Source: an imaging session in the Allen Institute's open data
# Deep visual cortex signals the changes a running mouse is too slow to report

On its first day with eight new pictures, this mouse looked almost unable to tell them apart. It earned a reward on 48% of picture changes, and it also licked on 36% of the 22 test trials in which nothing changed. Its visual cortex was doing far better. Excitatory cells deep in the primary visual area identified the new picture within 150 ms and doubled their activity, on failed trials about as much as on successful ones. The mouse then braked hard and licked, often just after the deadline.

Its habit of running, stopping and guessing also exposed other features of the circuit. Early licks postponed the next change, so one picture could repeat for more than a minute, long enough to reveal a small core of cells that keeps reporting it. The many stops showed that part of what looks like adaptation comes with standing still. And when a picture failed to appear, ten cells that the pictures normally hold down became the voice of the population.

## The circuit and the experiment

The primary visual cortex (V1) receives the eye's signals through the thalamus. Its excitatory cells respond to particular local patterns, under the control of several kinds of inhibitory interneuron. The 221 excitatory cells described here lay in one plane 375 µm below the surface. That is probably upper layer 5, near its border with layer 4, although the layer was not confirmed. Layer 5 is a main route from cortex to the rest of the brain.

The animal was a five-month-old female in the Allen Institute's Visual Behavior project, already trained on other pictures. For an hour, a natural picture flashed for 250 ms every 750 ms, with grey in between. Licking 150 to 750 ms after the picture changed earned water. There were 144 changes, and about 3% of flashes were omitted, something the mouse had met in four earlier sessions. Five minutes of grey screen came before and after the task, followed by ten showings of a 30-second film.

The cells carried the calcium indicator GCaMP6f and were imaged 31 times a second. "Activity" means the summed size of their calcium events, an indirect measure of firing, after subtracting the glow from surrounding nerve fibres. A "response" is activity in roughly the first third of a second of a flash. "Later repeats" are the fifth and subsequent flashes of a picture. All measurements come from this one session; other studies are named where they are used.

## 1. The change signal is present on misses

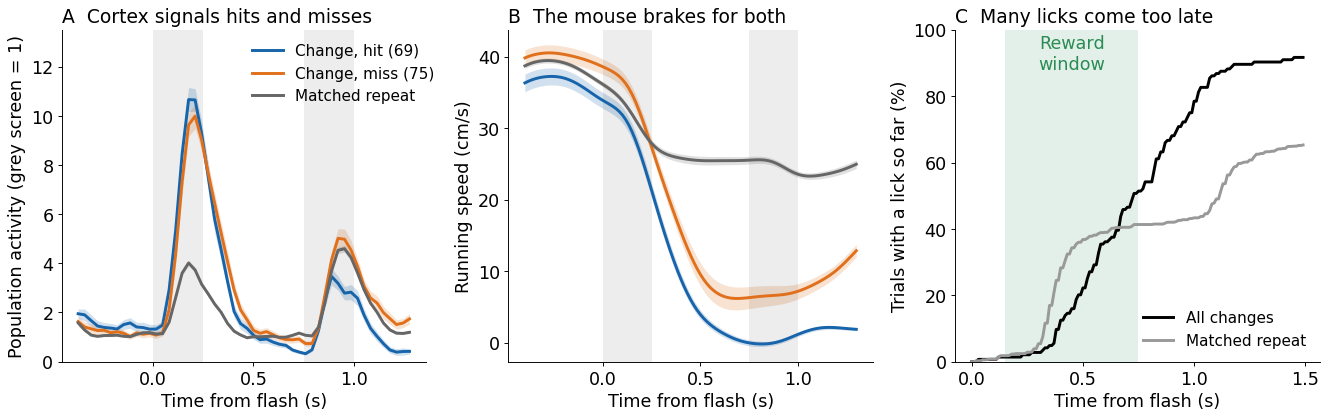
*Hits, misses and repeats matched for running speed and time since the last lick. Grey bars mark flashes; shading around curves is standard error.*

The population began to respond about 80 ms after a picture appeared. A changed picture evoked 2.2 times the activity of a later repeat (95% interval 2.1 to 2.3). On average 17 cells fired, compared with 7.5 on a repeat and 3 in an equal stretch of grey screen. The ratio was 2.1 at matched running speeds and 2.2 on flashes without eye jumps.

The outcome of the trial made little difference. For a given picture, the burst was 10% larger on hits than on misses, a gap that could be chance and that vanished when measured as fluorescence. The cells identified the picture on 97% of hits and 99% of misses. Their detailed pattern predicted the outcome only marginally, scoring 0.61 on a scale where 0.5 is chance and 1 is perfect.

The wheel shows that most misses were noticed. The mouse ran at a median of 37 cm/s and slowed to lick about every five seconds. After a change, its speed fell away from the usual course at about 230 ms. It halved its speed on 88% of changes, including 58 of the 75 misses, but on only 36% of matched repeats. In 59 of the misses, a lick arrived within about half a second after the deadline, where guessing would explain about 26.

The mouse appears to have had two ways of licking. Guesses were prepared: it slowed beforehand and licked about 360 ms after an ordinary flash. The cortical response to those 446 flashes was no larger than usual (ratio 1.01), so these cells showed no false change signal. Real changes brought slower licks, and even seemed to interrupt guesses. Licks within half a second followed 22% of changes but 37% of matched repeats.

Lick delay was unrelated to the size of the cortical burst and modestly related to prior running speed (rank correlation 0.23). Indeed, the picture with the best hit rate, 79%, evoked the weakest burst in this patch of cortex. The likely bottleneck therefore lies after V1, in turning a detection into a stop and a lick. One guess is that an unfamiliar picture first triggers a brief arrest of movement. The recording cannot show that these particular cells cause the braking.

## 2. Repetition thins the response to a small core

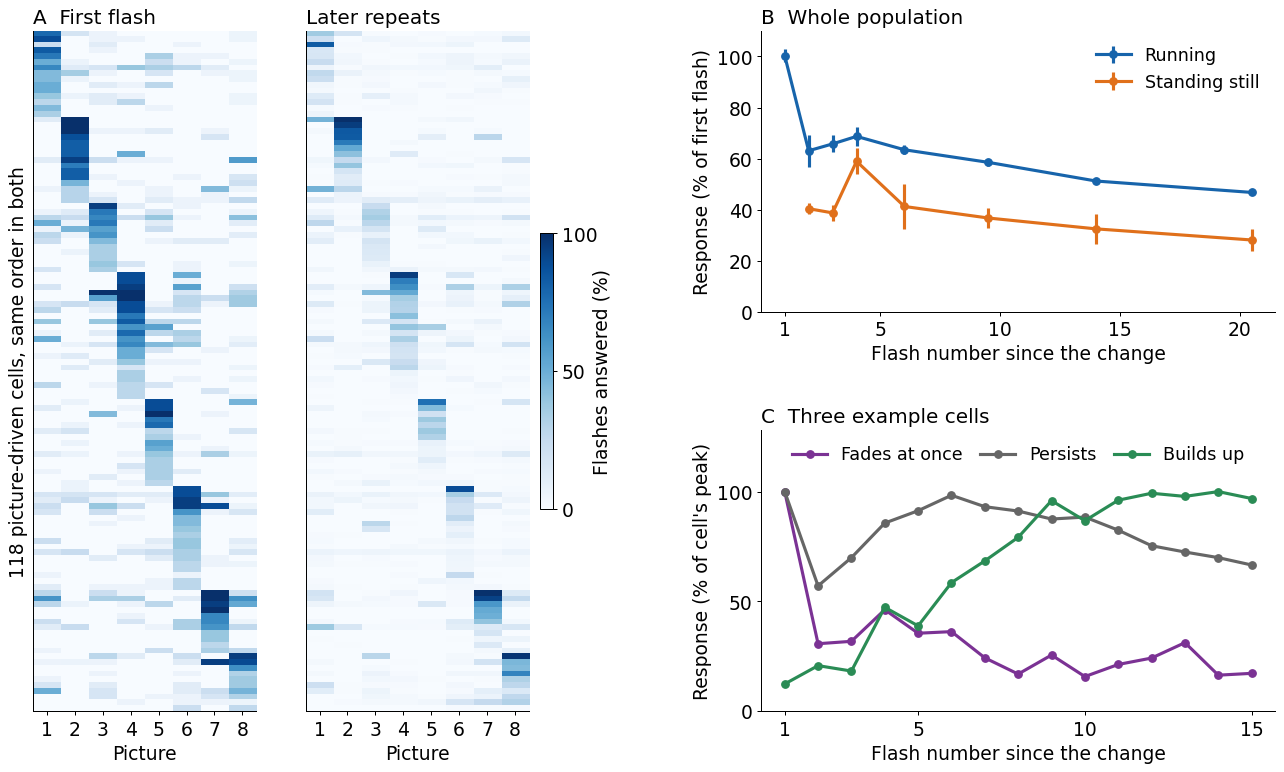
*A: how often each cell answered each picture, for cells that answered at least a quarter of the time in either condition. B: population response through a run of repeats. C: three selected cells viewing their preferred pictures.*

Each picture recruited its own small group. At a change, 63 cells (29%) answered some picture at least half the time, and 50 of them did so for only one picture. On later repeats just 19 cells (9%) met that standard, each for a single picture. Using equal numbers of trials, or a more lenient definition of an event, raises that count to between about 24 and 32.

Strong responses were not spared. The five cells that responded most to a picture's first flash kept about 45% of their evoked activity on later repeats, measured in separate trials, and the next fifteen kept about 40%. Individual cells mostly kept between 10% and 70%, regardless of their starting strength. The five cells that led during the repeats supplied about half of all activity then, and nearly as much at a change.

Adaptation had a fast and a slow part. While the mouse kept running, the response dropped to about 63% in a single flash, held there for several flashes, and then slid further. In the 42 longest runs of one picture, it lost another 32% between about 5 and 26 seconds, declining in 36 of them. One omitted flash did little to restore it, raising the next response by a fifth at most. The circuit's memory of a picture thus easily outlasts 1.25 seconds of grey.

A few cells went the other way. At least six grew significantly with repetition, and the example shown climbed about sevenfold over nine flashes. Such a cell carries information about how long its picture has been present.

Depression of recently used synapses is a plausible cause of the decline. A model built on it reproduces both neural adaptation and the errors mice make in this task (Hu and colleagues, 2021, PLoS Computational Biology). Weakened input would shrink large and small responses alike, leaving mainly those that began large still detectable. The indicator's poor sensitivity to single spikes probably exaggerates this thinning. The growing cells need something more, perhaps fading inhibition. In upper-layer V1, the balance between two interneuron types determines whether a cell weakens or strengthens during stimulation (Heintz and colleagues, 2022, Nature Communications).

## 3. Standing still mimics extra adaptation

Averaged over all trials, the second flash of a picture gave an oddly small response, and the next few partly recovered. That dip coincided with the stop. When the mouse was standing, as it was after 121 changes, the second response was 40% of the first, and still under 50% when no reward had come. On the 15 occasions when it kept running, the figure was 63%. The third flash, with more evenly divided trials, gave 39% and 66%. A third to a half of the apparent initial adaptation was therefore tied to behaviour.

Stops during later repeats had a similar effect, lowering responses by about 30%. Responses were level from 15 to more than 45 cm/s. They were about 10% lower at a slow walk, and halved at a complete standstill.

The brain shifted by about a third of a cell's width at each stop, but that is unlikely to be the explanation. The reduction was just as large in the 125 cells whose resting brightness barely changed during stops, and similar shifts during running left responses intact. Licking while still moving lowered responses by only about 7%. However, the mouse nearly always licked when it stood, so stillness and drinking posture cannot be fully separated. Nor did stopping simply silence the cortex. On the grey screen, activity rose around stops, most of all when the eyes also jumped.

Locomotion is known to strengthen visual responses in V1, through interactions among interneurons that depend on the stimulus (Dipoppa and colleagues, 2018, Neuron). This session suggests that the gain can fall within a second of stopping, even in an animal busy with a task.

## 4. Ten cells fill the gap when a picture is omitted

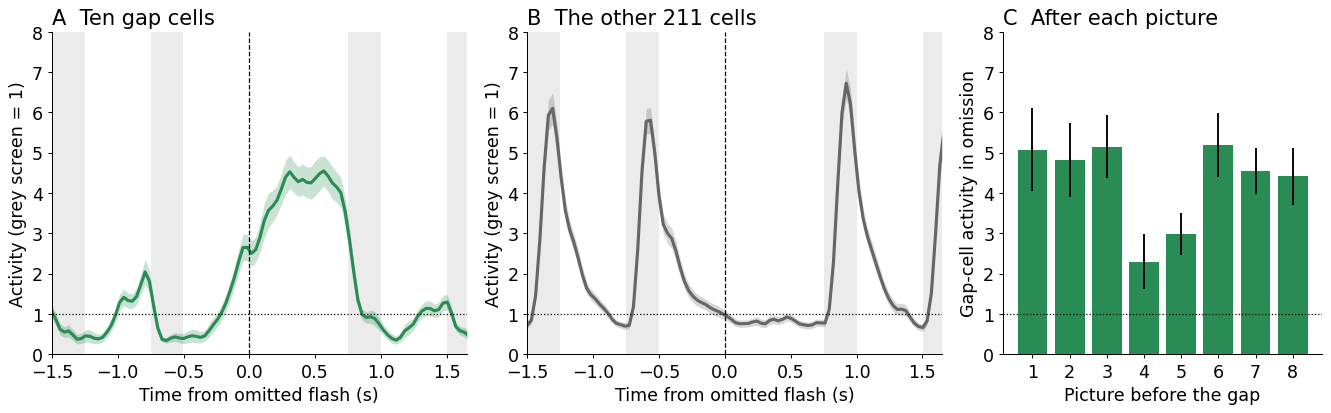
*Activity around 130 omissions, relative to each group's own level on a prolonged grey screen. Grey bars mark pictures, and the dashed line marks the missing one. Shading and error bars are standard errors.*

When a flash was omitted, most of the population simply settled to about its grey-screen level. Some ten cells (4.5%) instead climbed to about four times theirs, supplying two-thirds of all activity, and fell back when the next picture arrived. Three or four of them fired on a typical omission. Cells picked using half of the omissions showed the effect in the other half. It was also intact in 42 omissions with steady running and no licks or eye jumps.

These gap cells were unusual outside the task too. They produced 29% of all activity on the grey screen. Each repeated picture briefly pushed them down to about half of that resting level.

It is tempting to say that they detect a broken prediction, but their timing suggests something simpler. They began rising 100 to 300 ms before the flash was due, and did so in ordinary gaps as well. Normally the next picture cut the rise short, and an omission let it continue. The eventual height ranged from about two to five times the resting level depending on the preceding picture, although that difference could be chance (p about 0.1).

A plausible mechanism is release from inhibition, with a rebound that explains the overshoot, though anticipation of the next flash could look similar. Electrical recordings in this task likewise found that visual cortical neurons ramp through omissions without a distinct response at the expected time (Nitzan and Buzsáki, 2025, Science Advances). Upper-layer VIP interneurons, which can disinhibit excitatory cells, ramp during omissions of familiar pictures but hardly at all with novel ones (Garrett and colleagues, 2020, eLife). The deep excitatory ramp seen here occurred on the very first day with these pictures. It may therefore have a different source, although no interneurons were recorded.

## 5. A few chosen cells carry as much as a random crowd

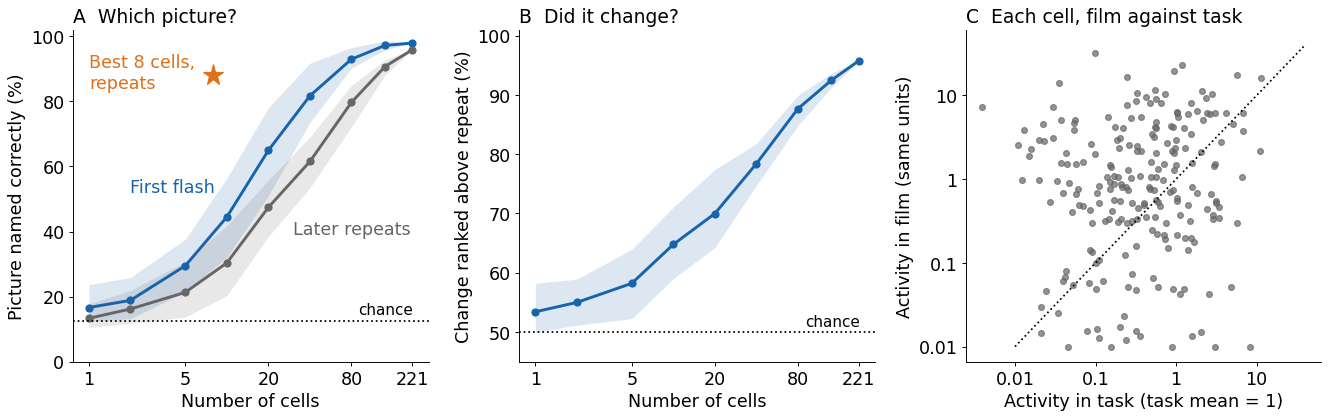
*A: naming the picture on held-out trials. B: how often a change activates more cells than a repeat. Bands span the middle 80% of random cell samples. C: each dot is a cell, and the dotted line marks equal activity (see section 8).*

The whole population identified the picture on 98% of first flashes, where chance is 12.5%. The information arrived quickly: accuracy was 35% at about 80 ms, 72% at 110 ms and 95% at 145 ms. That leaves roughly 80 ms before the mouse's braking became measurable.

Adaptation cost the full population almost nothing. Accuracy was 96% on later repeats and still 94% beyond the thirtieth flash. A readout trained only on repeats named 99% of first flashes, so the core keeps the same meaning throughout. What adaptation removed was redundancy. About 40 randomly chosen cells reached 80% accuracy on first flashes, whereas repeats required about 80 cells. Yet eight well-chosen cells, one for each picture, reached 88% on repeats they had not been chosen from.

A change could be detected just by counting active cells. With all 221 cells, a change outranked a repeat 96% of the time, or about 90% with stricter removal of the background glow. With 80 random cells the figure was 80 to 88%, and with 20 it was 70%. Here too, eight well-chosen cells reached 87% on fresh trials. A downstream neuron could thus detect changes with a few selected inputs or by pooling widely, and pooling should need no retraining for new pictures. Whether the brain uses either readout is a conjecture.

## 6. Cells driven by the same picture fluctuate weakly together

From one repeat to the next, the average correlation between two cells' departures from their usual responses was below 0.01. That largely reflects silence: for any one picture, about 85% of cells fired on fewer than one repeat in twenty. Subtracting the background glow also removes some shared activity.

The five leading cells for a picture were more closely coupled, with an average correlation of 0.10 across 79 pairs, excluding immediate neighbours, and up to twice that by other measures. Most of it remained after allowing for running, pupil size, gaze, licking and brain movement. Little remained between responses five flashes apart, which argues against slow drift. The gap cells also varied together from one omission to the next, at about 0.1.

Shared input, or connections among similarly tuned cells, could produce this coupling. It need not mark private groups: the leading cells also followed the glow of the whole field (0.1), and a widespread change in gain would show only in cells that were firing.

## 7. An hour of exposure changes less than a few seconds do

The pictures were new, so their responses might have been expected to collapse as they became familiar. They did not. The change response in the four quarters of the hour was 101%, 101%, 98% and 100% of its mean. Seven pictures made their first appearance as a change. Those responses ranged from half to twice the usual size, with no consistent excess.

Responses to repeats fell by about a fifth from the first quarter to the last. That is weak evidence for learning, because grey-screen activity also fell across the task, by 10 to 25% depending on the measure. Meanwhile the pupil's area grew by half, and the tissue drifted sideways by about one cell's width. Measured as fluorescence instead of events, the change response also declined, by about a tenth. Any habituation over the hour was modest at most.

The gap cells moved in the opposite direction, from 2.7 to 4.6 times their resting level, although the trend was less certain once picture and behaviour were allowed for. Nitzan and Buzsáki also reported omission activity growing through a session. A reasonable guess is that the larger effects of familiarity need days to form.

## 8. Most quiet cells answer other stimuli

Nearly half of the cells, 103, answered none of the pictures on even a quarter of flashes. Yet 70 of them fired at repeatable moments in the closing film. In all, 160 cells (72%) followed the film more consistently than chance. Cells are found by their activity, so any that stayed silent all session are missing from these fractions. Average activity in the film was 2.6 times that during the task, at a similar running speed but with a pupil a fifth larger than late in the task.

A cell's activity in the task said almost nothing about its activity in the film (rank correlation 0.11). Within either setting, the ranking was stable from the first half to the second (about 0.9). The film offers motion, many more patterns and no grey pauses, and any of these could explain its stronger drive. The small core that represents a repeated picture is therefore unlikely to be a fixed class of especially excitable neurons. It is more probably the handful of cells whose preferences that picture happens to match, and a different scene calls on a different handful.

